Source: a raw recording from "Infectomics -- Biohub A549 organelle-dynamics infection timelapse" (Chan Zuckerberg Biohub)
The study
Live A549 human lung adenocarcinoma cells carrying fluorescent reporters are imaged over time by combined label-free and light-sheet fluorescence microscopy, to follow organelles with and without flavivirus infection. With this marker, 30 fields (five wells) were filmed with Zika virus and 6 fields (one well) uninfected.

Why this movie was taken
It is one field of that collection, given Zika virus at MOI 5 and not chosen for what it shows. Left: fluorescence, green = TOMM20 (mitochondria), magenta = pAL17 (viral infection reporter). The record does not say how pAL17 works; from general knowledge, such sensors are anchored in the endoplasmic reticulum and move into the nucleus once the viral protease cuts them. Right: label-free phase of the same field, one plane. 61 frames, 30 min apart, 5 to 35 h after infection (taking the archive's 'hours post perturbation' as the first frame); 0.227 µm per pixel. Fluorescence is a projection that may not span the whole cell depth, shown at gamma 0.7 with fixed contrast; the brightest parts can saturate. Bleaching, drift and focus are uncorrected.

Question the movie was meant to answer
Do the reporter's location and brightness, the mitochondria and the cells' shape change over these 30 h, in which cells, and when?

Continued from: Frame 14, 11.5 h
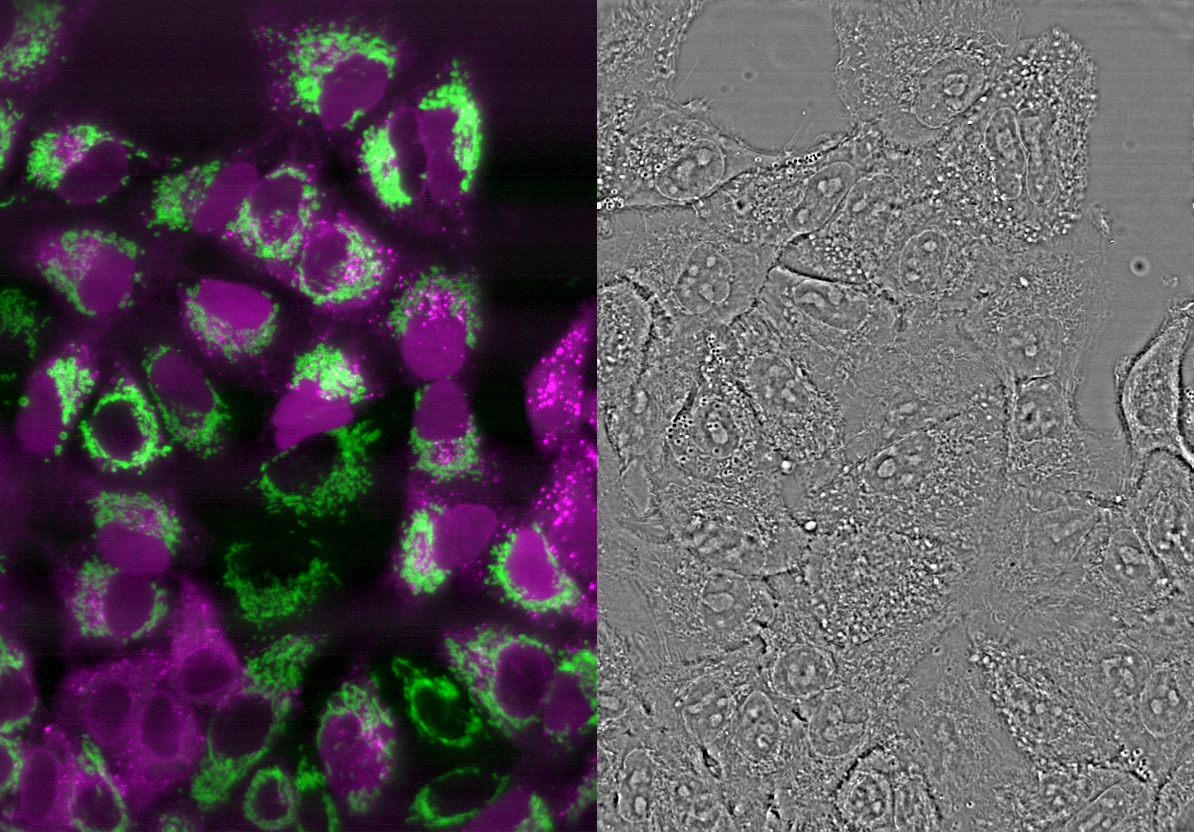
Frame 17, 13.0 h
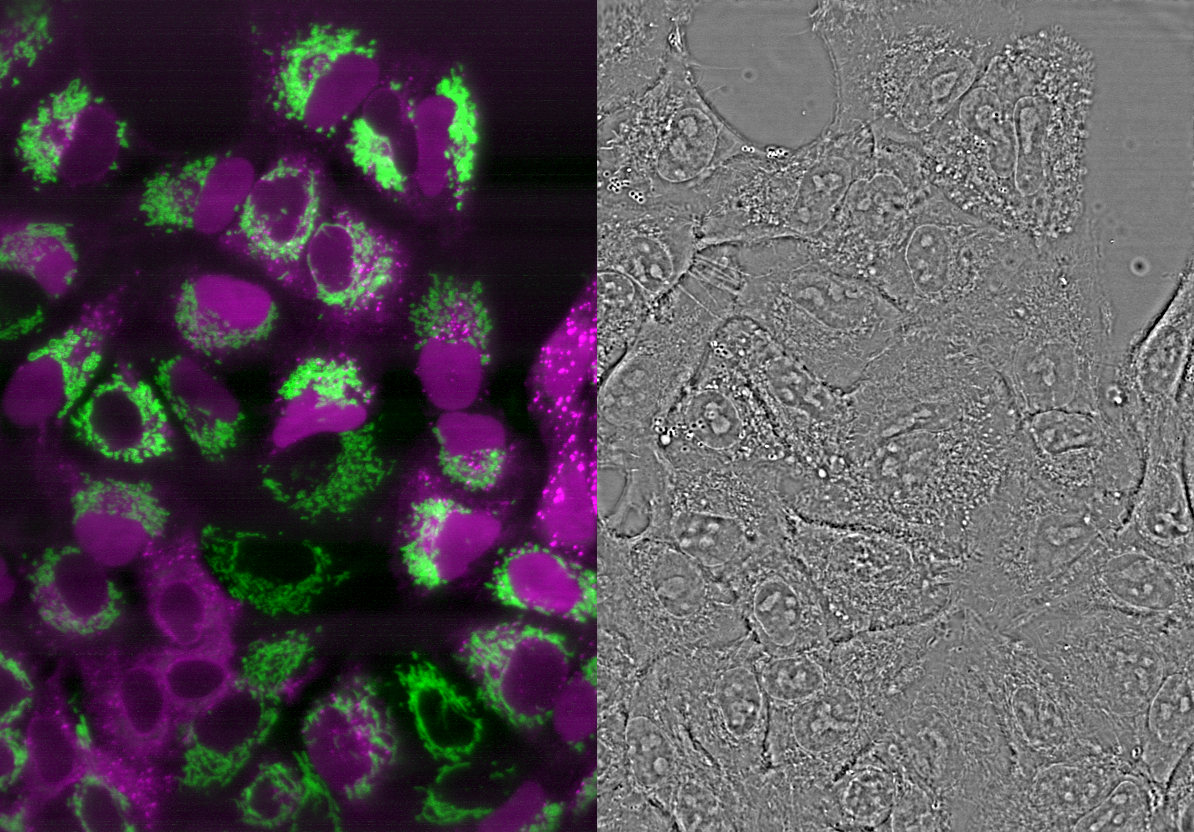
Reporter import spreads to a second cell. The candidate cell's nucleus stays filled and brightens further by 12.0-13.0 h, to well over twice its 8.5 h level, over an oval outline that phase shows intact. Its left neighbour, whose nucleus was dim until 10.5 h, doubles by 12.5-13.0 h. Two adjacent nuclei rising over dimming cytoplasm make import of protease-cleaved pAL17 the likeliest explanation, although focus could alter single frames. The lower-left group keeps nuclei dimmer than cytoplasm, so the response is not uniform.

In the mid-cluster cell, elongated nucleoli lie within the tapering pAL17 area, which also brightens modestly; the corner is probably part of a deformed nucleus.

Hollow TOMM20 rings persist in several left-side cells, without matching nuclear brightening. The lower pAL17-poor cell redistributes its mitochondria from crescent to ring. A cell at the left moves away, leaving retraction fibres; none rounds up.

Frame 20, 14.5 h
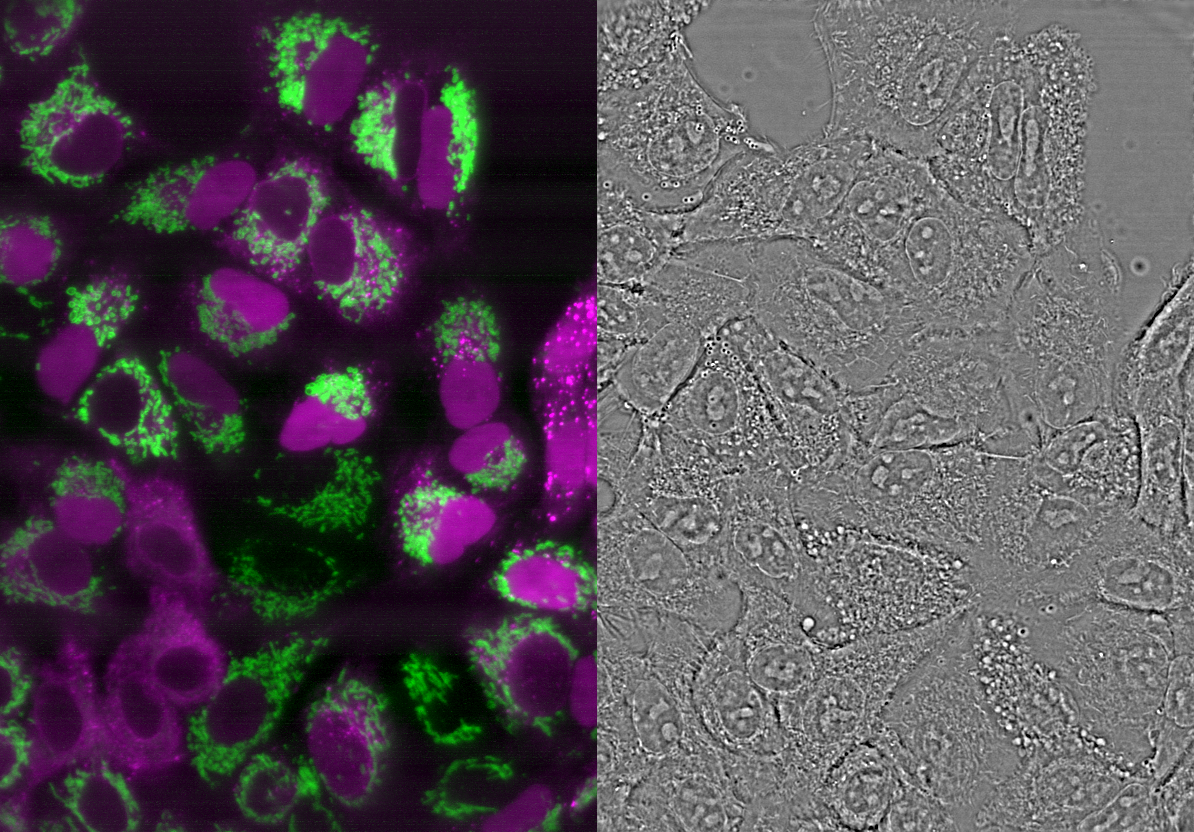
Nuclear pAL17 is now rising steadily in neighbouring cells, the clearest infection-like response so far. Between 13.0 and 14.5 h the candidate's nucleus brightens by about a third and its left neighbour's by about half, while the cytoplasm between them stays dim; the right-hand puncta-rich cell also fills its nucleus. Continued release of reporter by viral protease would produce such a ramp. The lower-left group still excludes the reporter, so these cells are uninfected, later in infection or otherwise unresponsive.

In the mid-cluster cell, the pAL17 area is now a notched, lobed nucleus against a tighter cap of TOMM20 rings.

Two pAL17-poor cells, one of the lower-right daughters and the lower mid-field cell, again show conspicuous refractile granules after a fainter spell around 12.5-13.0 h. TOMM20 changes from a ring to a clump in the daughter, and dims and thins out in the other. Zika can cause vacuolation, but the granules were there by 10.0 h and their visibility varies with focus, so lipid droplets or other stress are as plausible, and these cells carry too little pAL17 to report protease activity.

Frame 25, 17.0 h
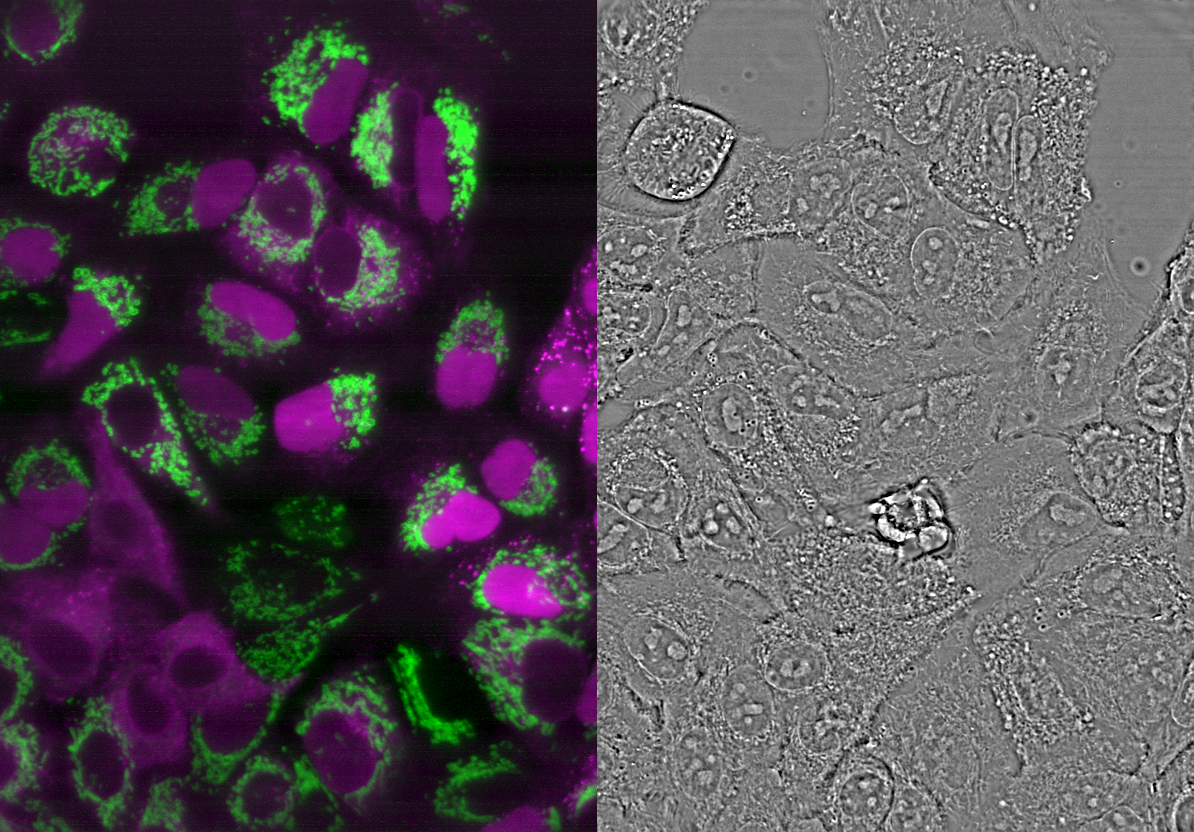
One pAL17-poor cell now dies, probably by apoptosis. The upper of the mid-field pair is still spread with a TOMM20 network at 15.0 h. By 15.5 h it has collapsed into a cluster of refractile blebs, and it stays shrunken through 17.0 h without dividing. Its mitochondria first clump, then break into puncta over a faint TOMM20 haze. Zika can trigger such death, but with so little pAL17, infection of this cell is unproven and background death remains possible. The two granular pAL17-poor cells survive with mitochondria retained, so their granules did not announce rapid death.

At the upper-left gap edge, a cell rounds abruptly at 17.0 h, scattering short mitochondria and losing nuclear pAL17 without blebbing, probably entering mitosis.

The candidate and its left neighbour keep accumulating nuclear pAL17, each about a third brighter than at 14.5 h and roughly four times its dimmest earlier level; nuclear shapes change from frame to frame. Both daughters of the first free-edge division now also have clearly nuclear reporter, so cells can divide and later show the response. The mid-cluster nucleus stays strong, and the lower-left group still excludes pAL17.

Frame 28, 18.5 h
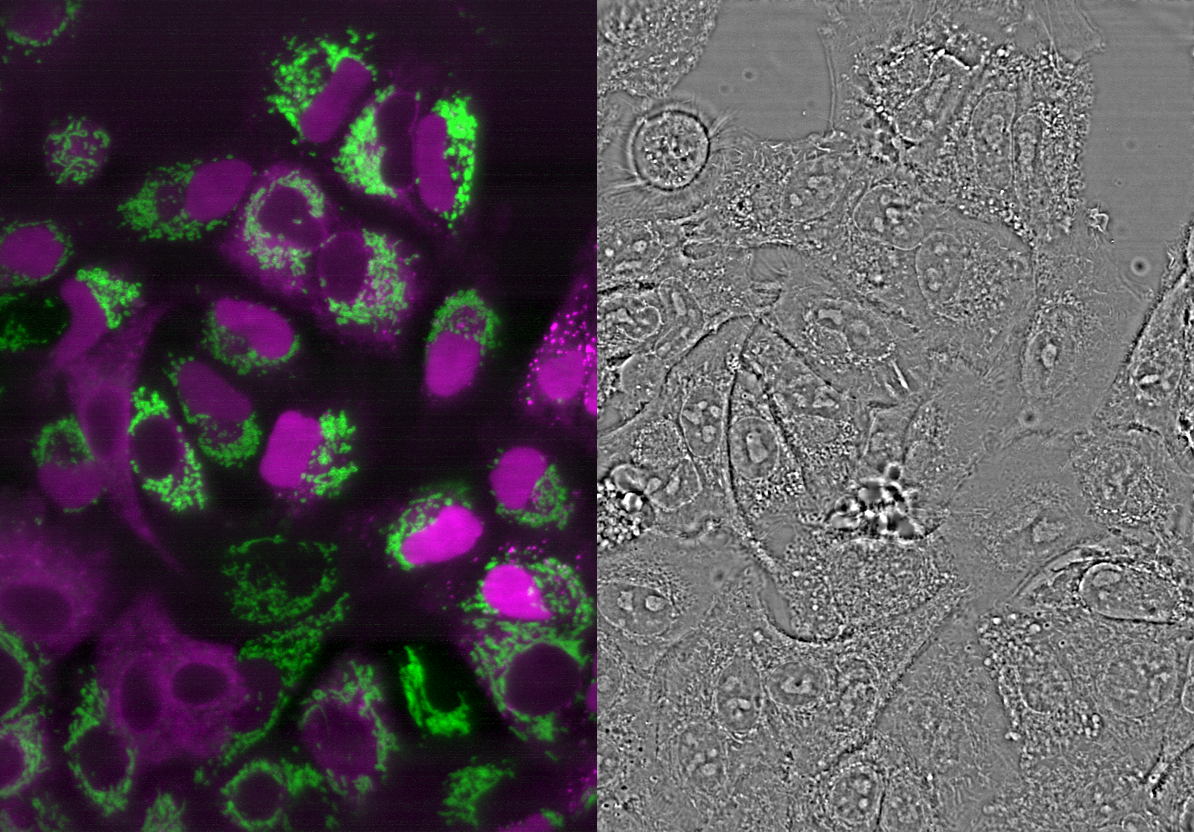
A second cell dies, at the left margin, and this one probably carried pAL17. It is spread at 17.0 h, its edges become refractile and bleb at 17.5 h, and by 18.0 h it has collapsed into a cluster of blebs, which fits apoptosis. One of two overlapping pAL17-positive nuclei there fades, while the neighbour keeps its nucleus and mitochondria. Its pAL17 was only moderate, so infection remains unproven. In the first dying cell, the last TOMM20 haze is almost gone by 18.0 h, although bleb remnants persist in phase.

The rounded cell at the upper-left gap edge becomes a smooth sphere held by retraction fibres but has not divided after 1.5 h, longer than the earlier mitoses. Mitotic delay now competes with simple mitosis; its dimming TOMM20 may reflect a taller cell leaving the projection.

A reporter-excluding cell from the lower-left group migrates up as a long spindle, beside a pAL17-poor cell that narrows. Strongly nuclear pAL17 cells show no sustained further rise.

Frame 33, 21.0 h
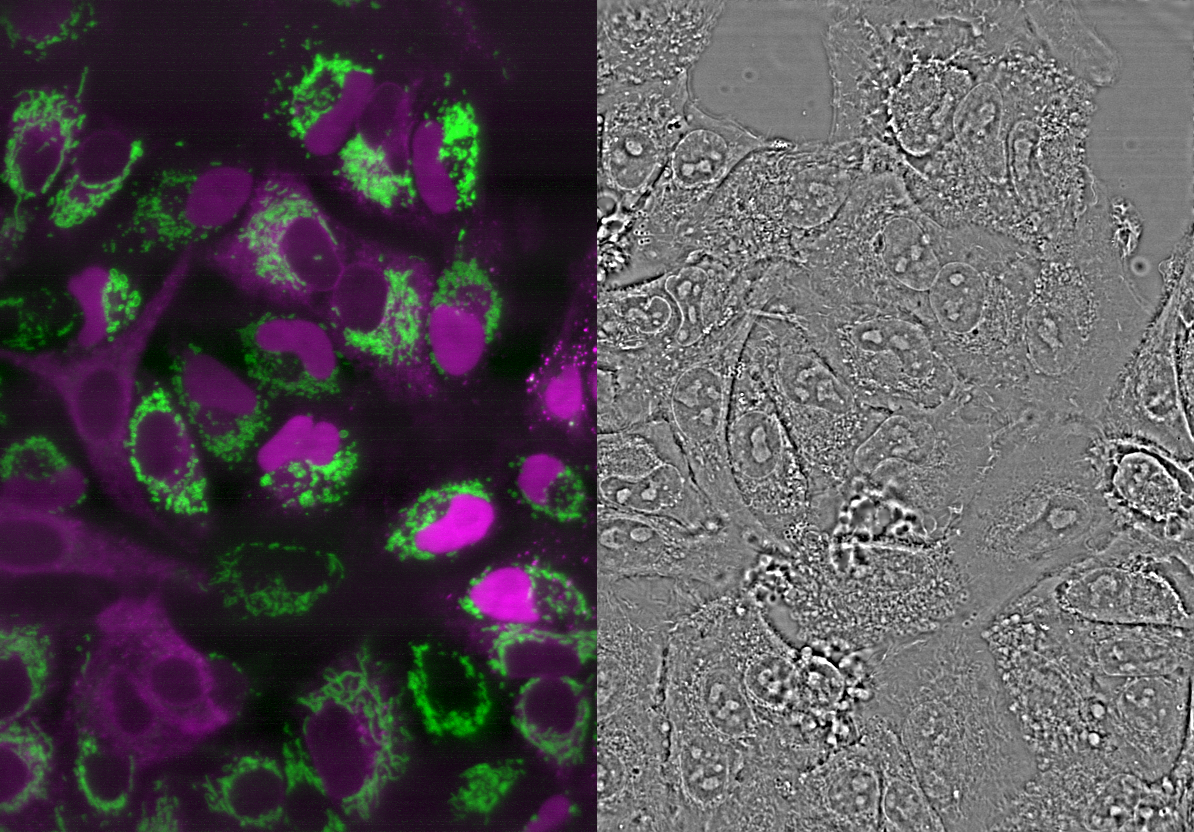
Division and death now run side by side, and the deaths include a cell with nuclear pAL17. At the left margin, a cell with a clearly pAL17-positive nucleus loses that signal between 20.0 and 20.5 h as phase shows blebs in its place, probably apoptosis. By 21.0 h the slender pAL17-poor cell beside the lower-left group has also collapsed into blebs, and its threadlike TOMM20 network is gone from the projection, through fragmentation or because the body has lifted.

The rounded upper-left cell blebs at 19.0 h, when phase already suggests two lobes, and is two daughters by 19.5 h that respread; blebbing is common during cytokinesis, so its mitosis was slow rather than fatal. A reporter-excluding cell at lower right rounds and divides between 19.0 and 20.0 h.

The strongly pAL17-positive mid-cluster nucleus becomes deeply cleft against coarse TOMM20 rings, and a moderately positive nucleus above it becomes kidney-shaped. Zika is known to gather ER into replication compartments of 50-300 square micrometres beside the nucleus (PMC10754076); a body that size could indent it, so this strengthens the case for infection. Reporter-excluding nuclei mostly stay oval.

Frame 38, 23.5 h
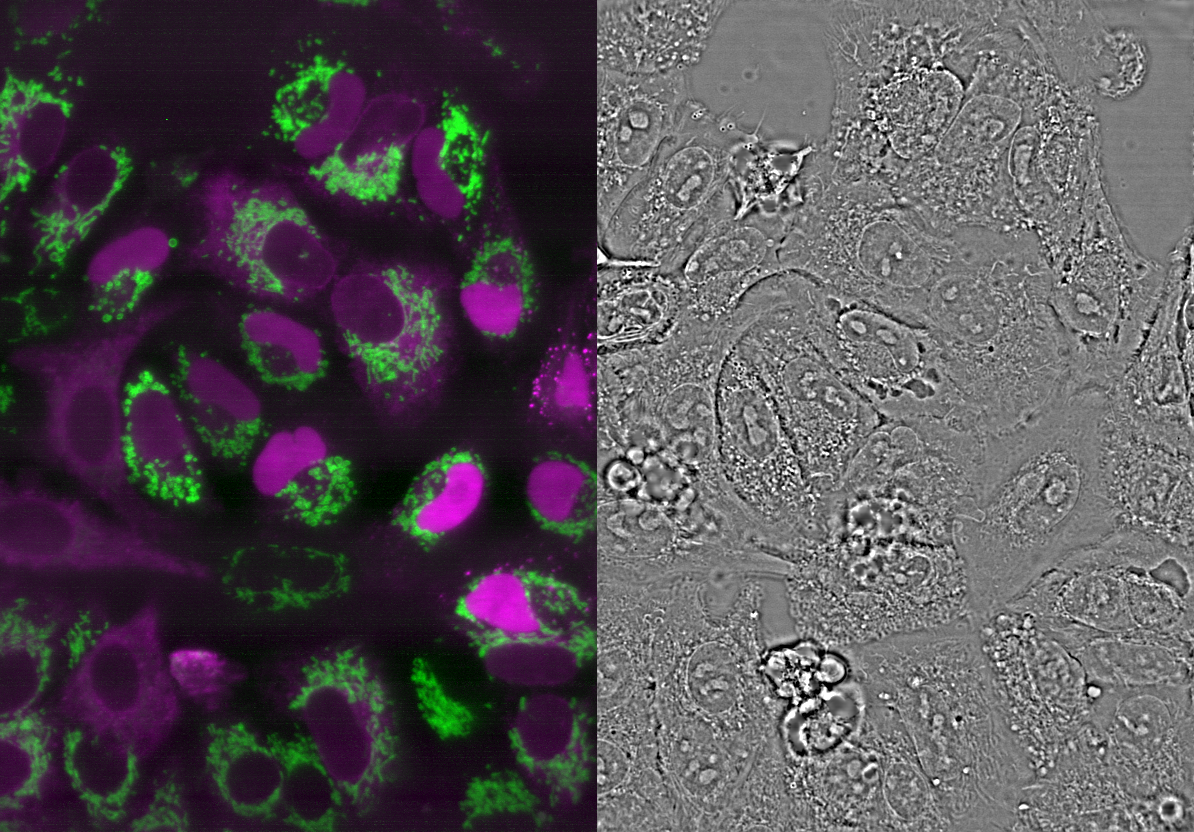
Death is now spreading through the field, in cells with and without nuclear pAL17. Below the upper gap, a moderately nuclear cell is intact at 22.0 h, but by 22.5 h it is a bleb cluster without its nuclear signal, its TOMM20 reduced to a fading clump. A similar left-margin cell blebs at 23.5 h. One reporter-excluding cell of the lower-left group also blebs by 22.0 h, its pAL17 concentrating in a compact remnant. Apoptosis is likely in all three, but that last death shows that dying does not require visible nuclear reporter. The slender pAL17-poor cell's remains show TOMM20 as puncta in a haze from 21.5 h, gone by 23.0 h, so its mitochondria fragmented before the signal was lost.

Survivors strengthen the infection case. In the mid-cluster cell, mitochondria form a basket around a pAL17-free zone that presses on the lobed nucleus, and the strongly nuclear cell at the upper right gains a similarly flattened nucleus. Viral ER compartments could occupy these zones, though no marker shows them. Cells with dim, reporter-excluding nuclei keep threadlike mitochondria.

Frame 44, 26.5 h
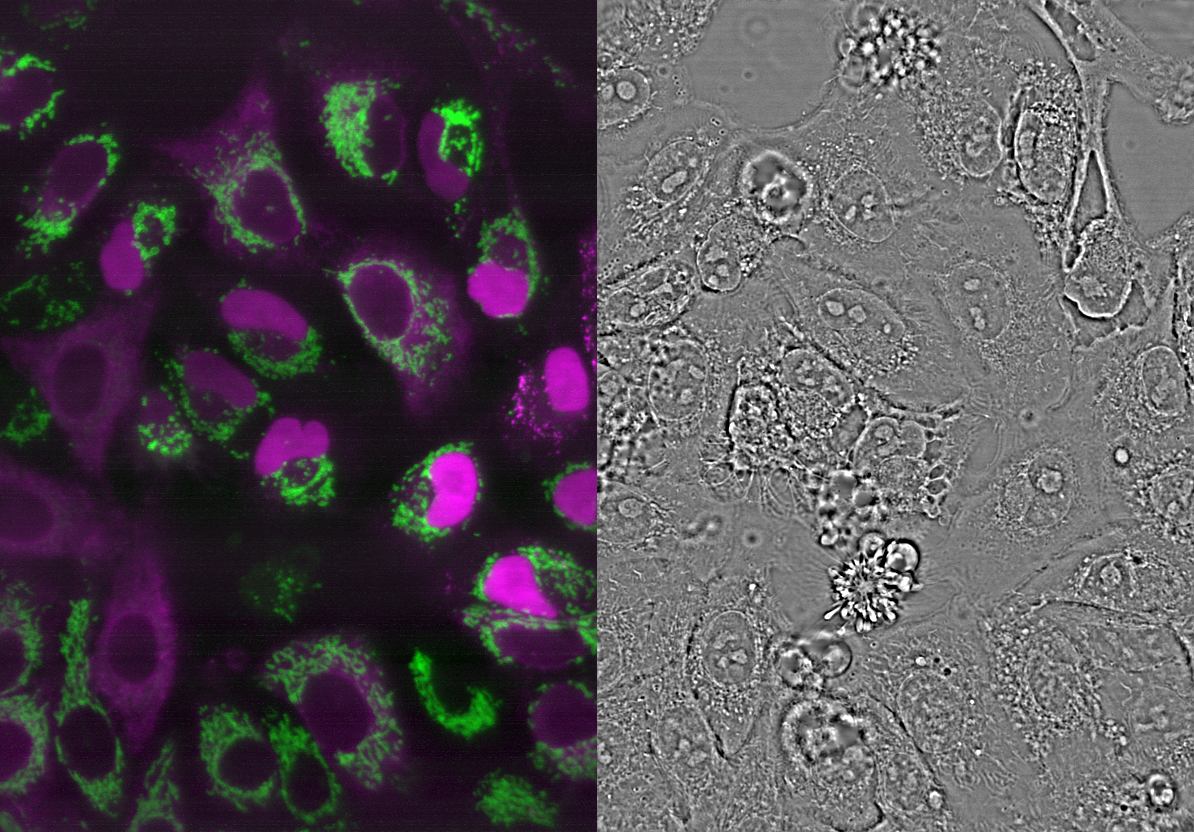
Cells keep dying one by one, each collapsing quickly after hours of apparent stability. The top-edge cell with nuclear pAL17 goes first: by 24.0 h phase shows blebs, its nuclear signal has shrunk to a small remnant and its mitochondrial cap is gone. A mid-field pAL17-poor cell, probably the survivor of the earlier pair, keeps its TOMM20 ring through 25.5 h, then becomes a faint clump beneath blebs at 26.0 h. Between 26.0 and 26.5 h the left-side cell with hollow mitochondria shrinks and loses nuclear pAL17 while TOMM20 clumps in a haze. Apoptosis is likely in all three, but again not confined to reporter-positive cells. The corpse below the upper gap swells into a smooth sphere, perhaps secondary necrosis.

In the candidate cell, mitochondria now encircle a pAL17-free zone beside a compacted nucleus, matching the presumed viral compartment in the mid-cluster cell, whose margin is retracting into lacy strands by 26.5 h. Two central reporter-excluding cells stay spread with threadlike mitochondria.

